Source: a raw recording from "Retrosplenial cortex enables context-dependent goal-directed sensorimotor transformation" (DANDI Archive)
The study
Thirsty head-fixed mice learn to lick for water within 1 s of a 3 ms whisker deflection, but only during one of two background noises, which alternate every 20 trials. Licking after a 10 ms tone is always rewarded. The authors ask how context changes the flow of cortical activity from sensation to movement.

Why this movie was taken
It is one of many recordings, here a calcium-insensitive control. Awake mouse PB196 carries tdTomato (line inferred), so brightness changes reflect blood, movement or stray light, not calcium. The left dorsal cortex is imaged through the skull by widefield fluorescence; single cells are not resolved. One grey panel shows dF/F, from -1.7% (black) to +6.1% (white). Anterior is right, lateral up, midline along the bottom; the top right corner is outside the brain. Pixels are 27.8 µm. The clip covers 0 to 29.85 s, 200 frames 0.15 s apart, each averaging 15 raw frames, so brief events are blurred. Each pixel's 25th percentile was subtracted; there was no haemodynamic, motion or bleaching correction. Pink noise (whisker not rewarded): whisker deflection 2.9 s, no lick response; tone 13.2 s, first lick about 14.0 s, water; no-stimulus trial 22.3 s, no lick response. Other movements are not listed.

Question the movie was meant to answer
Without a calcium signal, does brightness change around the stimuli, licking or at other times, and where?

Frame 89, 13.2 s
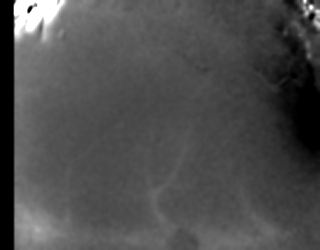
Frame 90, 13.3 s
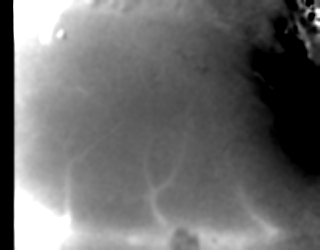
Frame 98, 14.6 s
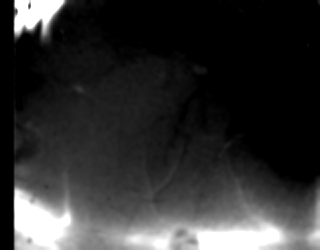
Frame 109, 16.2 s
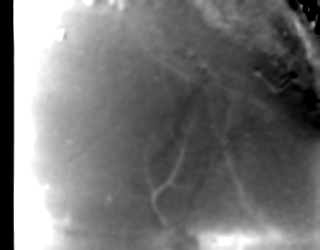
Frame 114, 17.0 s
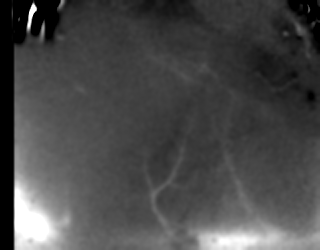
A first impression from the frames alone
The preparation seems to settle into a new resting position after the tone and licking, seen both at the margin and in a cortical vessel. Seen: the anterolateral specks keep one arrangement before the tone, lose it from 13.3 s, and hold a different one from about 19.5 s to the end. The anterior limb of the V-shaped vessel is mostly a single dark line before the tone (2.5, 5.8, 9.3 s). Later it is often a paired bright and dark line (19.8, 21.3, 26.4-27.2 s), even in frames with similar frontal brightness. Established: a fixed structure displaced by less than its width gives paired edges in baseline-subtracted images. Inference: a small lasting lateral offset of frontal cortex or the whole head, rather than blood that failed to recover. Such hysteresis would add false steps between trials in uncorrected widefield data.

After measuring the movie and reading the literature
Edge marks rearranged; brain vessels showed no shift
In one recording of a control mouse, bright marks at the edge of the picture took on a lasting new pattern during a period that included a tone and licking, but none of seven measured stretches of brain vessel showed a lasting sideways shift, so the marks alone are no evidence that the brain or head settled in a new position.

Raw frames and behaviour video were unavailable, so absolute registration, the decisive test, could not be run. The question is whether a movement bout leaves a head-fixed mouse in a new resting position, adding false steps to widefield data. The reader saw two signs in a calcium-insensitive control: specks at the anterolateral edge, and paired edges on a V-shaped frontal vessel.

The speck half is real in this one recording. The pattern correlates 0.76 with itself before 12.3 s and 0.78 after 19.5 s, but -0.09 across, also with brightness matched. It is not cleanly triggered by the tone: it begins to dissolve at about 11 s, and the posterior corner changed at 8.1 and 10.8 s. Clipping obscures much of 13.3-16 s.

The vessel half fails. On the V, 37 of 82 frames before and 32 of 70 after have paired edges; a stricter threshold gives 12 and 18. The displacement-like component does not step (0.000, p 0.98), and paired lines are plain before the tone. Six further vessel segments also show none (p 0.37-0.99), so 7 of 7 are negative. Results against me are a 0.3, 0.2 pixel offset between two V maps, odd differences on two coarsely drawn vessel lines that vanished on retracing, and a partly rigid shift of the extreme corner (r 0.68). Frame by frame, V position wanders more than its average differs.

The null has a visible control. In another session of this mouse the whole field jumps at about 26.3 s and stays; the same six lines then change by 0.13-0.94. An injected shift on the V is detected too. That jump comes about 5.5 s after the last listed first lick.

No post-lick edge change demonstrably repeats (0 of 5 movies; two with licks, one testable). In the testable one, specks returned after two licks and partly after a third; a calcium mouse toggled its edge without tone or lick.

I conclude, at about 70%, that edge structures or light were rearranged without a detectable lasting lateral shift of cortex. What the specks are, and whether body movement moved them, is inference. Height, tilt or focus change, or a shift below about 0.3 pixel, is not excluded. Symmetric vessel changes are significant in only one of six segments, so they settle nothing about blood or focus.

The paper passages I read report trial-averaged controls and returned nothing on motion correction. The nearest opened paper describes settling after head fixation and uses marks outside the window to correct motion. What remains is a caution that such marks can change without the cortex visibly following.

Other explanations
1) Small lasting lateral displacement of frontal cortex or whole head (the reader's). About 8%. For: stable new speck state; this mouse's image can jump and stay; 0.3, 0.2 px V-map offset. Against: no odd step in 7 of 7 segments; V position equal within its own wander.
2) Tilt, height or focus change, or a displacement too small for low-contrast vessels but visible in high-contrast specks. About 15%. For: a symmetric vessel change is allowed by it. Against: symmetric steps are significant in only 1 of 6 segments (anterior, 0.181, p 0.00; others p 0.27-0.53) and partly begin before the tone; specks match best at 4-7 px, weakly. Not excluded.
3) Changed light with nothing moving. About 7%. For: large opposite brightness swings at the two edges. Against: speck locations differ in brightness-matched frames.
4) Blood volume or oxygenation: could explain the symmetric vessel change, indistinguishable here from focus; cannot explain marks outside brain.
5) Processing: percentile subtraction, smoothing and 15-frame averaging affect appearance and hide brief motion; clipping hides 13.3-16 s. They do not by themselves create two stable patterns.

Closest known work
Nearest opened: PMC4909937 (passages), home-cage widefield imaging. It reports mechanical settling in the first 0.3-3 s after head fixation, shifts between fixations, and using cement or paint outside the window to correct focus-related motion. Same: settling and marks outside brain as motion reporters. Differs: settling follows fixation, not a trial. Left as new: only a single-recording example in which edge marks changed lastingly while vessels showed no lateral shift; a technical caution.
PMC12119086 (opened by passages): GFP signals in mouse cortex, mostly attributed to haemodynamic occlusion; says locomotion, chewing and licking drive brain movement. Differs: transient motion, cranial window.
PMC7332290 (opened): tighter restraint gives minimal motion artefact; no steps described.
PMC7318612 (abstract only): z-motion correction with vessels as reference.

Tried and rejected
First V line was about 2 px off the trough: third component and a near-trough step gave roll p 0.01, the trough p 0.06; retraced, the odd step was 0.000 and the even step p 0.33. Coarse lines on other vessels were retraced with circular-shift nulls; my earlier statement that interior vessels generally brighten symmetrically is withdrawn, since only 1 of 6 steps is significant. Projection on the 302 jump: slope -0.002 (pre-tone control -0.001), but it tests one direction in an imperfectly aligned session. The pair metric falls when a derivative of the tested sign is injected, so it only tests the reader's visual claim. The optimiser fit returned no output and was replaced by a grid search. Circular-shift nulls have few independent blocks, so they are weak.

